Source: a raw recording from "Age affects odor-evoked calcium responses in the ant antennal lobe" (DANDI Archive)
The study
The authors image odour responses across the antennal lobe of living clonal raider ants (Ooceraea biroi), comparing nurse-like ants about two weeks old with forager-like ants about two months old. Five general odorants and two alarm pheromones were given at 3% or 48%; paraffin oil was the solvent.

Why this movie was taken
It is one of many recordings made to ask whether odour coding differs with age. A 60-day-old worker received 48% 3-hexanone, a general odorant, triggered from 2.4 to 7.4 s. GCaMP6s (ObirOrco-QF2, 15xQUAS-GCaMP6s; ie1-DsRed also in the line) reports calcium in Orco-positive olfactory sensory axons in the glomeruli. Right antennal lobe; up is lateral, right is anterior, though the display may be rotated or mirrored. Two-photon volumes, 1.21 s apart, 40 frames, 0 to 47.18 s; 0.385 µm per pixel. Top row: mean of 4 planes 25-70 µm deep; bottom row: mean of 4 planes 85-130 µm deep; glomeruli outside these planes are missed. Left: fluorescence, with separate contrast per row. Right: dF/F against the first 3 volumes (dark grey no change, brighter a rise, darker a fall). Planes were aligned in x and y only: depth shifts can cause flicker or lobe-wide mottling, and bleaching can cause slow dimming. Not chosen for its content; it may be uneventful.

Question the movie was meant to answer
Does calcium in the imaged parts of the lobe change around the 3-hexanone stimulus, and if so where, when and in which direction?

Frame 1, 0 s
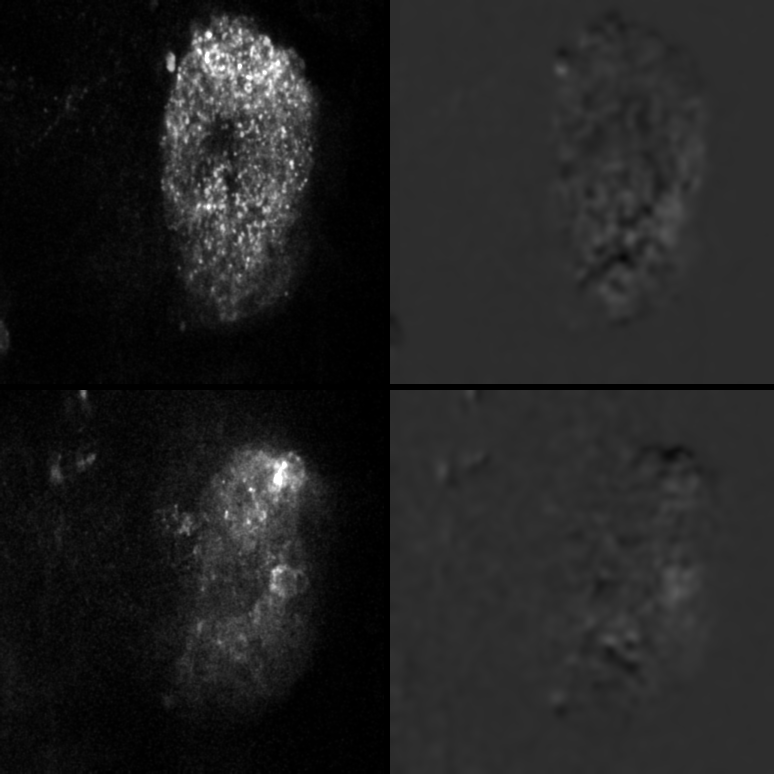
The antennal lobe is the ant brain's first olfactory relay. Olfactory sensory neurons in the antenna usually express one odorant receptor together with the co-receptor Orco, and neurons sharing a receptor generally converge on one glomerulus, of which clonal raider ants have about 500. When an odorant opens these receptor channels, spikes reach the axon terminals and calcium enters, driving transmitter release onto projection and local neurons. GCaMP6s reports that presynaptic calcium, so a response here would be sensory input, not the lobe's output. The experiment asks which glomeruli a strong dose of 3-hexanone recruits in a 60-day-old, forager-like worker.

No odour has been triggered yet, and the axons are at rest. In the shallow planes they fill the lobe with dense puncta, probably varicosities and terminals, around a darker centre that may hold less labelled neurite. In the deep planes labelling is sparser, with a bright cluster near the lateral-anterior tip and one rounded glomerulus on the anterior side. dF/F is nearly flat. That glomerulus is slightly above baseline, but this volume belongs to the baseline itself, so spontaneous activity or slight movement is likelier than odour coding; paired light-dark mottling elsewhere fits movement.

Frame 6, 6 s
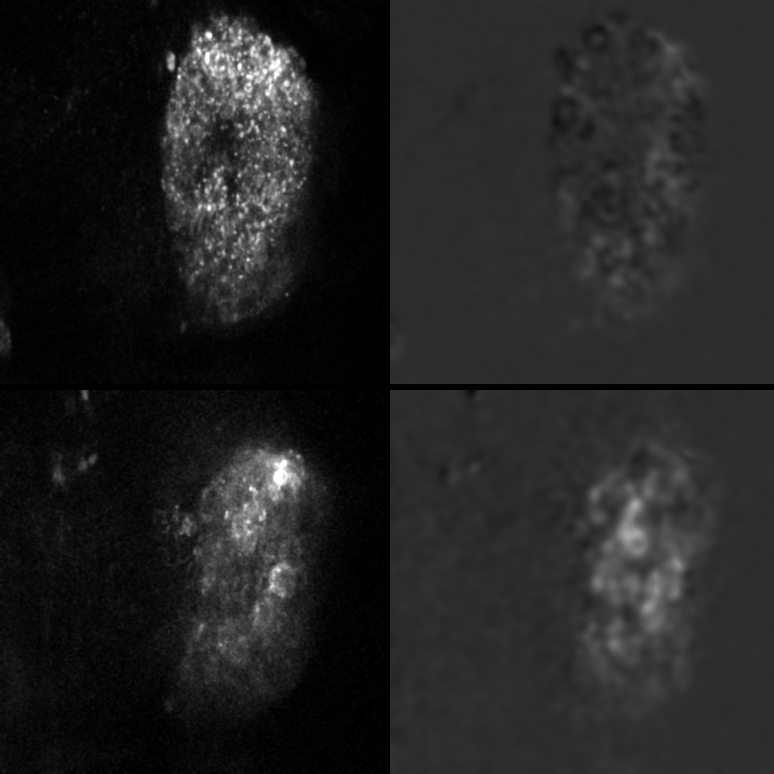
Sensory axons in the deep lobe are now probably taking up calcium in response to 3-hexanone. Their GCaMP6s signal stays near baseline until about 4 s, rises faintly in a few central and lateral spots at 5 s, then increases across much of the deep lobe by 6 s. The strongest rise is in a central streak ending in a small ring, with another group on the anterior side. In other Hymenoptera, sensory axons end mainly in the outer rind of a glomerulus, so the ring may be one activated glomerulus seen in section.

The lag of more than 2 s after the trigger probably combines odour delivery, indicator rise and slow volume sampling. Such breadth could mean that 48% odour recruits many receptor types, though a depth shift could add to it; persistence will help decide. Shallow axons show only weak, mixed changes, slightly positive on the anterior side. The rounded anterior glomerulus dipped at 2-4 s, so its early brightness was not odour coding, but at 5-6 s it rises in step with its neighbours, to about 30% above baseline, and so probably joins the response.

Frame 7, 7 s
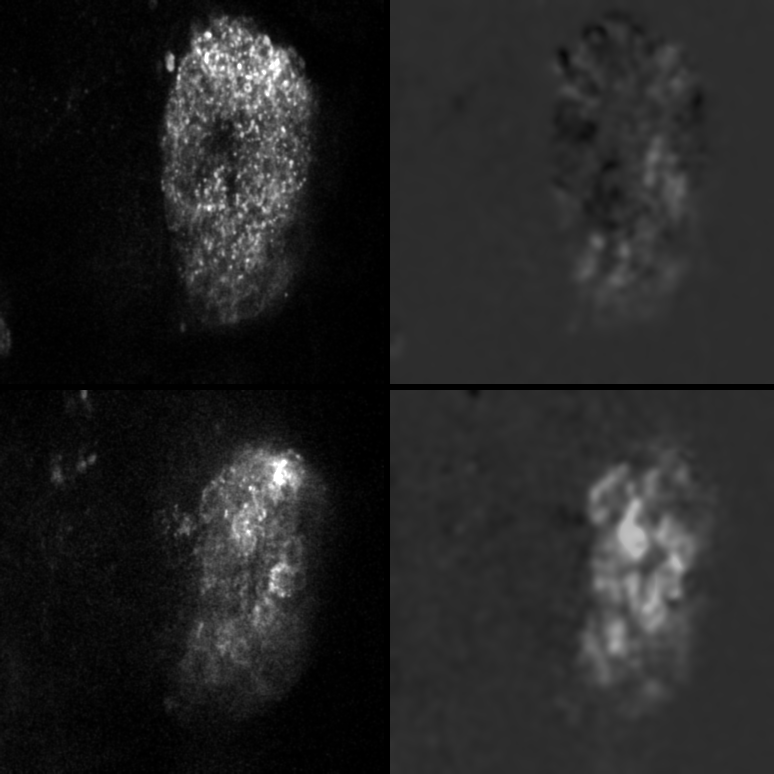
The deep sensory axons are still accumulating calcium while 3-hexanone remains on, and the response is resolving into distinct foci. The central streak and ring now form one solid, strongest focus, and the matching axons are visibly brighter in raw GCaMP6s fluorescence. The ring's filled centre probably reflects stronger signal blurred across the four averaged planes, so it need not mean that calcium has entered the glomerular core.

An arc near the posterior-lateral edge, the anterior group and two medial patches have strengthened where they first appeared, while gaps between them stay near baseline. Growth at fixed sites favours odour-evoked input over a depth shift. The pattern fits several receptor types being recruited unequally at this high dose, with the indicator still integrating ongoing spikes.

In the shallow lobe, axons on the anterior side and toward the medial end rise modestly. Posterior and lateral spots darken, which could be suppression or slight movement.

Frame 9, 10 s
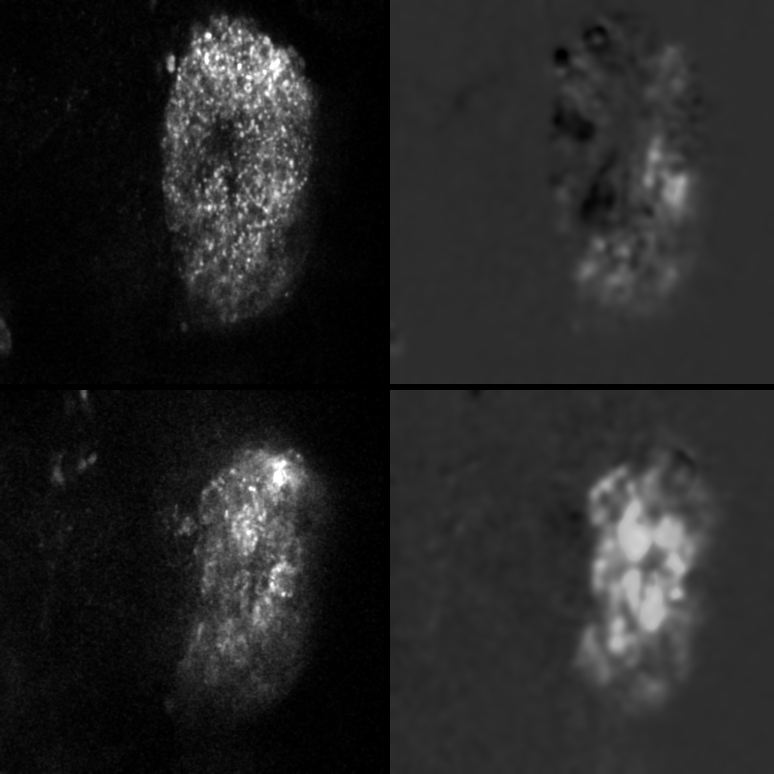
The deep sensory axons keep gaining calcium after the trigger ends at 7.4 s, so the input outlasts the nominal pulse. The anterior neighbour of the central focus and two foci medial to it now approach its strength. The flat top of the central focus is partly a compressed scale, because its axons still brighten from about 2 to 2.3 times their resting fluorescence between 7 and 10 s; the small medial group changes little after 8 s, and the rounded anterior glomerulus has climbed to nearly 70% above baseline. Lingering odour, continued receptor firing and slow calcium or GCaMP6s decay could each explain the overrun. Unequal growth suggests that glomeruli differ in gain or time course. The bright lateral-anterior cluster rose only about 15% at 5-8 s and is already slipping back, so high resting fluorescence does not predict odour sensitivity.

Shallow axons on the anterior side also strengthen steadily, supporting a real but smaller response there. Meanwhile the posterior-lateral and centro-medial patches dim by about 15% at fixed sites while their puncta keep nearly the same arrangement and the lobe as a whole does not dim. Displacement and bleaching explain that poorly, so reduced tonic firing or presynaptic inhibition by local neurons is likelier; in Drosophila some odours silence constitutively active receptors (PMC5676773). Slight movement remains plausible for the sharp-edged dark spots near the lateral end.

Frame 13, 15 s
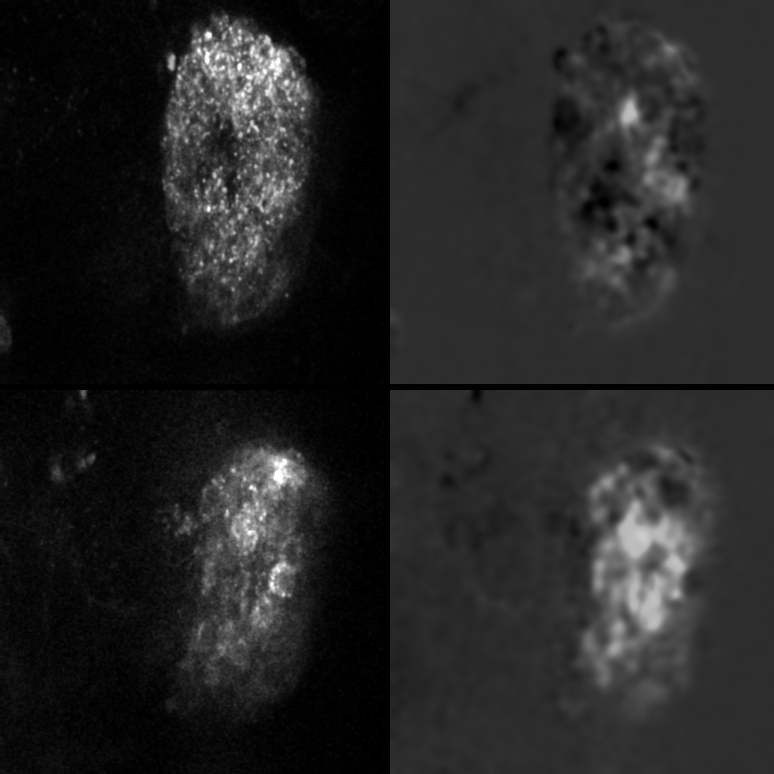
The deep response has passed its broad peak and is beginning to decay unevenly, more than 7 s after the trigger ended. The central focus, its anterior neighbour and the two larger medial foci lose only a small part of their rise, while the small medial group falls from about 70% to 50% above baseline. Calcium clearance and GCaMP6s decay would lower the signal gradually; the persistent foci may reflect continued receptor firing or stronger initial loading. The rounded anterior glomerulus reached its own peak, about 70%, at 12 s. Its bright rim fits axons ending in its rind, and its punctate pattern hardly changes as it brightens, so calcium explains the rise better than a focus change does.

In the shallow lobe, a compact focus just lateral to the dark centre appears at 11 s and grows through 15 s to about 75%, while the anterior rise weakens and the medial one holds. The focus fills in between puncta that stay where they were. A late-recruited or spontaneously active glomerulus is therefore likelier than drift of the active deep tissue beneath it, though a small depth shift is not excluded. Fine light-dark speckle does increase, suggesting slight drift, but the two dark patches hold near -15% with their puncta largely in place, so reduced calcium there remains plausible.

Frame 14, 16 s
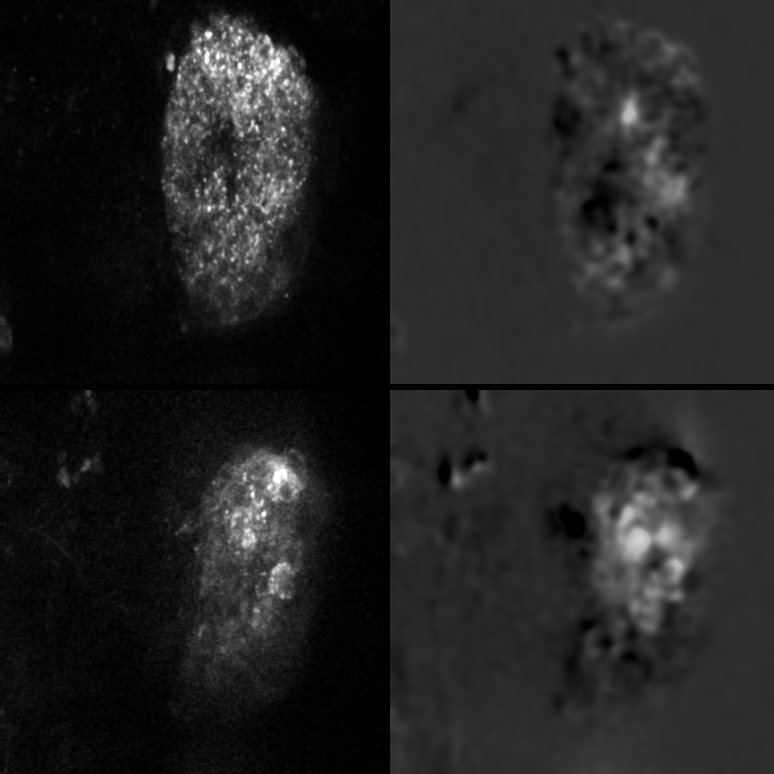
The brain has probably moved within the ant's head, so the sudden change in the deep lobe should not be read as a sudden end to the odour response. Within one volume the larger medial foci lose more than half of their rise, the small medial group returns to baseline, the medial end drops below it, and a dark band appears along the lateral-anterior edge. Labelled structures posterior to the lobe, outside the glomeruli, also shift, leaving paired light and dark marks. The rounded anterior glomerulus changes from a rim into a granular disc, as expected if the planes now graze its axon-rich rind instead of crossing its middle. Muscle contraction or haemolymph pumping could cause such a movement.

The central focus remains strongest, and its anterior neighbours stay raised, so calcium is probably still elevated there, though their decay cannot be measured across this jump.

The shallow lobe barely changes: its compact focus and anterior rise persist. Because planes are scanned in sequence, the movement may have come while the deep ones were being sampled.

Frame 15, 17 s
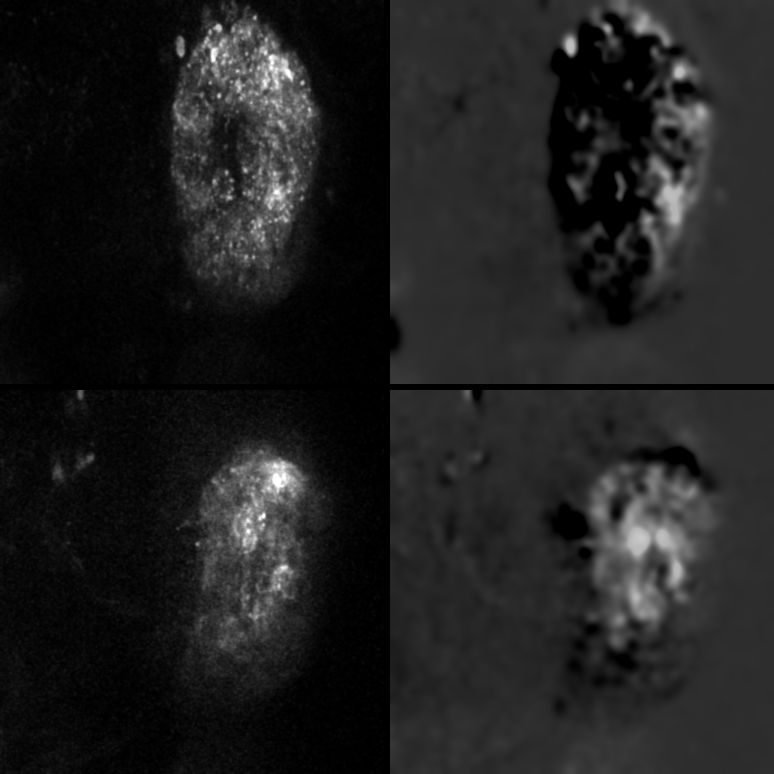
The brain's movement has now reached the shallow planes, so their abrupt darkening is not widespread odour inhibition. Within one volume the lobe's outline shifts laterally and anteriorly, the puncta pattern is replaced, the dark centre widens, and a small labelled body just outside the posterior-lateral edge leaves a light-dark pair. Losses over the posterior and central lobe facing gains along the anterior edge fit displaced, differently labelled tissue rather than axons changing their calcium. The deep planes jumped one volume earlier, which supports motion beginning partway through the 16 s scan.

The compact shallow focus vanishes with the shift, so its loss cannot be read as decay. The anterior rise overlaps its earlier site, but its brightening is now confounded.

In the deep lobe, the central focus and its anterior neighbour remain the strongest pair, probably because calcium there is still raised. The rounded anterior glomerulus loses its disc shape, suggesting the tissue is still moving in depth.

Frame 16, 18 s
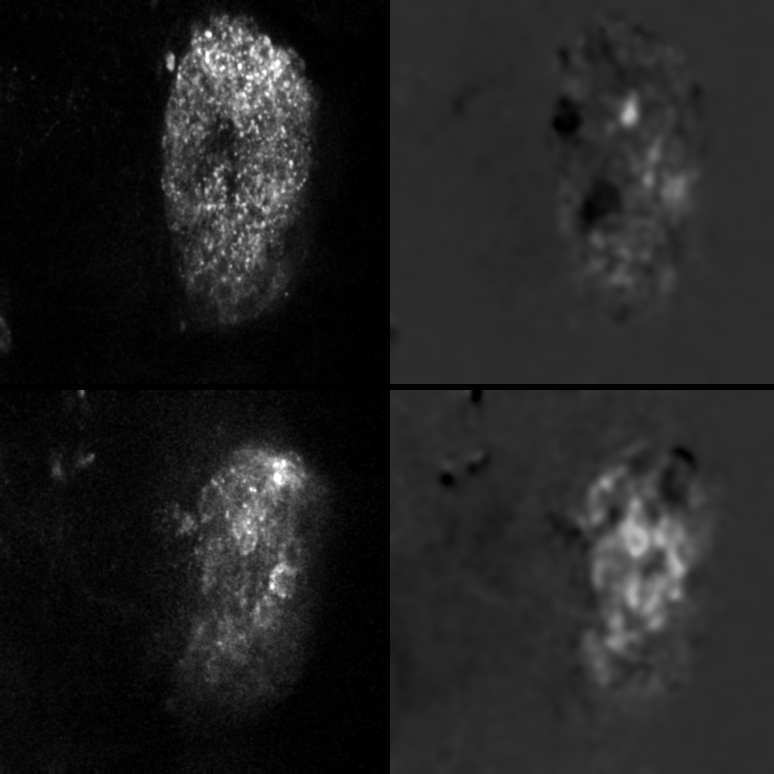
The brain has largely settled back into place, so the lobe-wide loss at 17 s was a brief displacement, not inhibition. Shallow axons regain their outline and dense puncta, and most return near baseline. The compact focus lateral to the dark centre and the anterior patch reappear, so calcium probably stayed raised there through the movement. The focus could still reflect a small remaining depth offset.

Two rounded dark patches, posterior-lateral and centro-medial, also return while their surroundings are nearly flat. They are about as dim as before the movement and their puncta are back in place, which supports reduced calcium in particular glomeruli, through less tonic firing or presynaptic inhibition, though local tissue displacement is not excluded.

In the deep lobe, medial foci are again above baseline, confirming that their drop at 16 s was mostly motion. The central focus is a ring again and dimmer, consistent with calcium falling in rind axons, or with a slightly different section. The bright lateral-anterior cluster has meanwhile slipped just below its baseline. The deep response thus outlasts the trigger by over 10 s.

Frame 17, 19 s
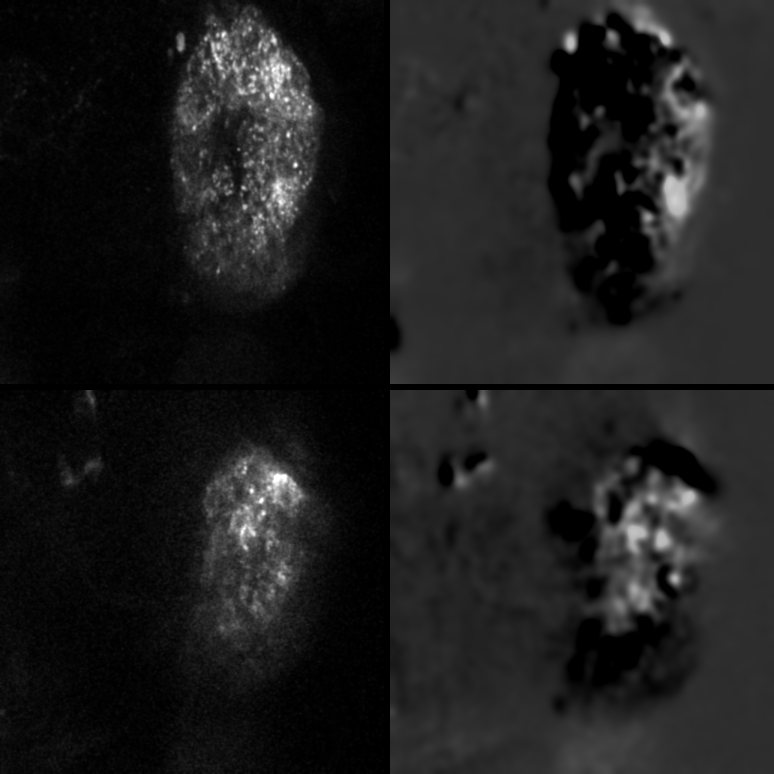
The brain has been displaced again, so the return at 18 s was only a pause, and the new shallow darkening is not inhibition. Shallow axons lose signal across the posterior and central lobe while the lobe's outline and the small body beside it shift laterally and anteriorly, much as at 17 s. A repeated shift in the same direction suggests bouts of muscle contraction or internal pumping, though neither is visible here. Shallow and deep planes are both affected, so the movement probably spanned most of this scan.

The deep section shrinks at its medial end, the rounded anterior glomerulus is no longer recognisable, and structures posterior to the lobe leave light-dark pairs, pointing to movement in depth as well as sideways. Central deep axons still exceed baseline, probably from lingering odour-evoked calcium. The shallow anterior patch becomes much brighter near its earlier site, but different tissue entering the planes could explain this, so I would not call it a new response.

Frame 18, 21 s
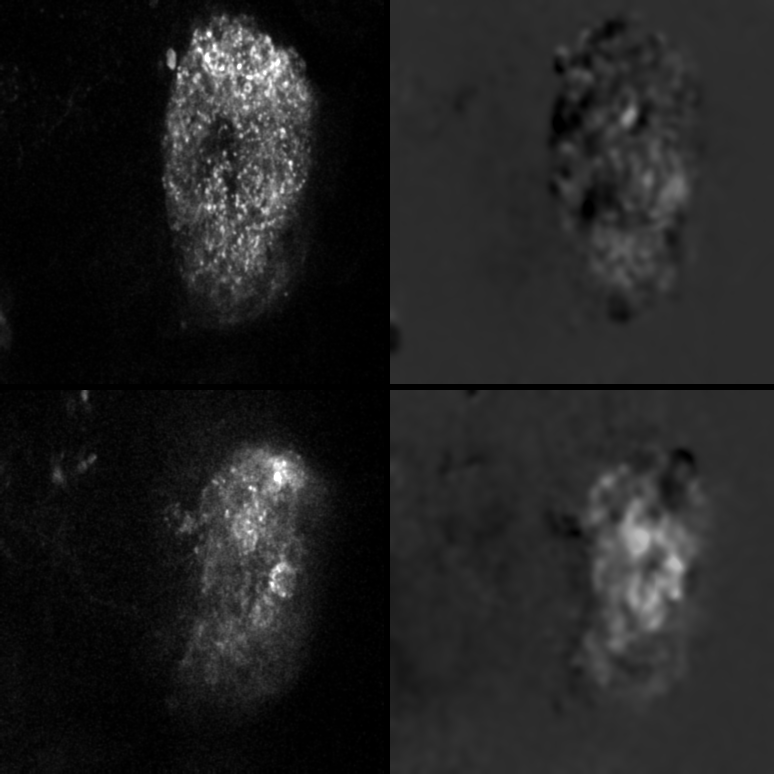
The brain has again returned close to its resting position, so the large shallow losses at 19 s were displacement, not inhibition. Shallow axons regain their dense puncta and outline within one volume, and the anterior patch drops back to a modest rise, so most of its surge was different tissue entering the planes. The compact focus lateral to the dark centre reappears, though weaker, fitting either lingering calcium or a persistent depth offset. A diffuse medial rise is about as large as at 18 s, so it probably belongs to the same fading odour response. Dark patches along the posterior edge and centro-medially remain ambiguous because the realignment may be incomplete.

In the deep lobe, the medial end and the rounded anterior glomerulus return. The central focus, medial foci and that glomerulus's anterior rim exceed baseline, so odour-evoked calcium probably persists about 13 s after the trigger ended. Residual odour, prolonged receptor firing or slow calcium clearance could sustain it. The rim's brightness, beside a darker core, could also come from a small offset.

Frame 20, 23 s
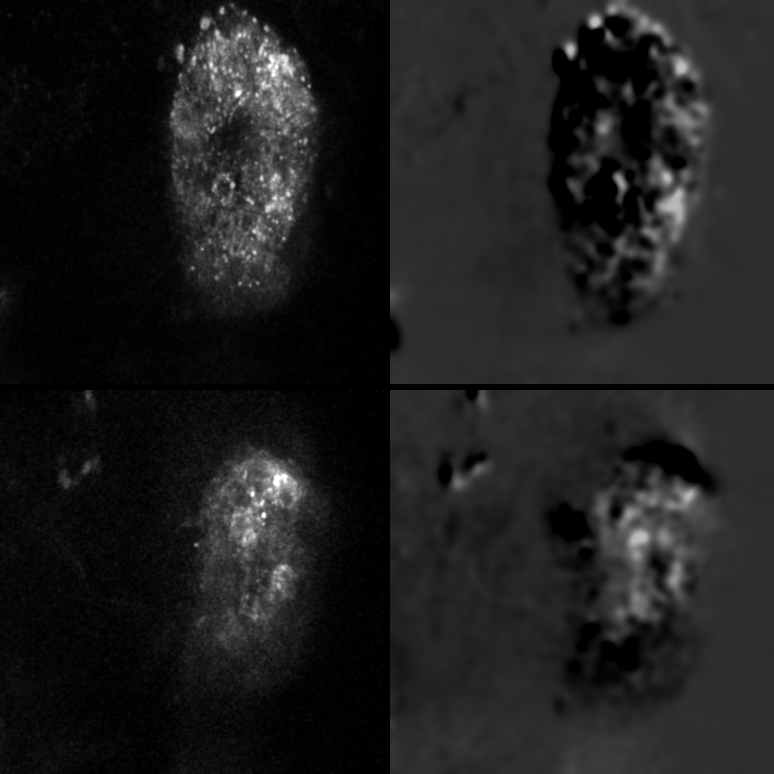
The brain settled fully at 22 s and was displaced again at 23 s, so this new widespread darkening is also not inhibition. The shallow outline shifts laterally and anteriorly as before, and both deep ends lose signal. A small ringed profile, probably a glomerulus's axon-rich rind, comes into view medial to the dark centre, as expected if the planes now cut a different depth. Intermittent shifts in the same direction still suggest muscle contraction or internal pumping.

The quiet 22 s volume is the more informative one. With most shallow axons near baseline, the compact focus and anterior patch stay raised and the two rounded dark patches reappear, which strengthens the case for locally reduced calcium there, through less tonic firing or presynaptic inhibition. The diffuse medial rise also persists, only slightly weaker than at 21 s, so it is probably real lingering calcium. Deep axons keep their central, anterior and medial foci at 22 s, so odour-evoked calcium probably lingers more than 14 s after the trigger ended, decaying slowly.

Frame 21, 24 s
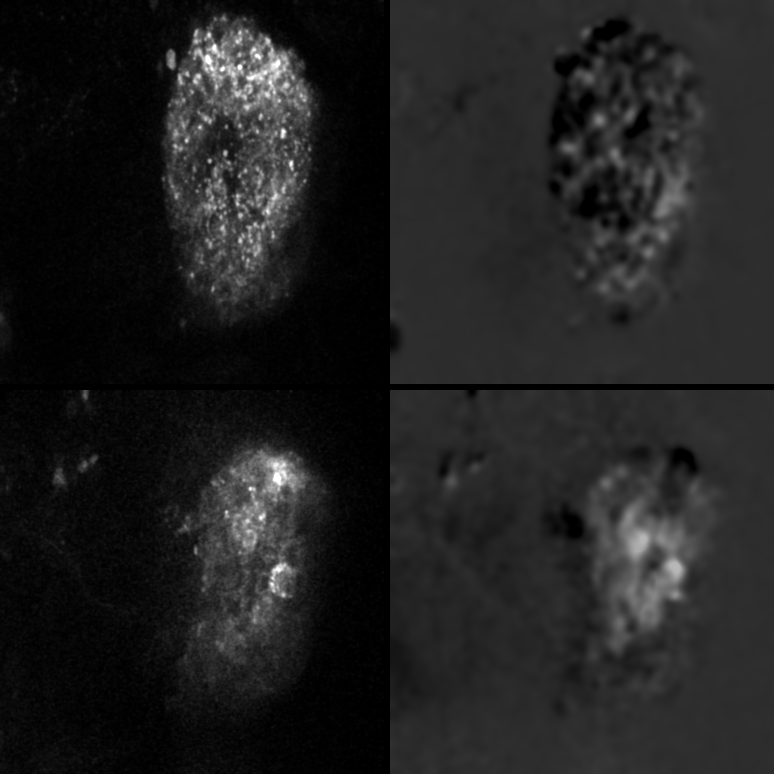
The brain is moving back toward its resting position but has not fully returned, so most of the recovery since 23 s is tissue realigning, not axons regaining calcium. In the deep lobe, the dark band at the lateral-anterior edge shrinks to a spot, the medial losses largely fade, and light-dark pairs posterior to the lobe weaken without vanishing. In the shallow lobe, the small ringed profile disappears as dense puncta return and the anterior surge falls to a modest rise. The remaining posterior and centro-medial darkening therefore cannot be read as suppression here.

The deep central focus stays above baseline at nearly the same site through both displacement and return, and the medial foci form a continuous raised streak again. Odour-evoked calcium thus probably persists about 17 s after the trigger ended. The rounded anterior glomerulus regains its bright rim, strongest laterally, and at about 65% above baseline it now exceeds the central focus, at about 50%. It may be decaying more slowly, though the slightly dark spot beside it suggests that residual displacement could exaggerate its rise.

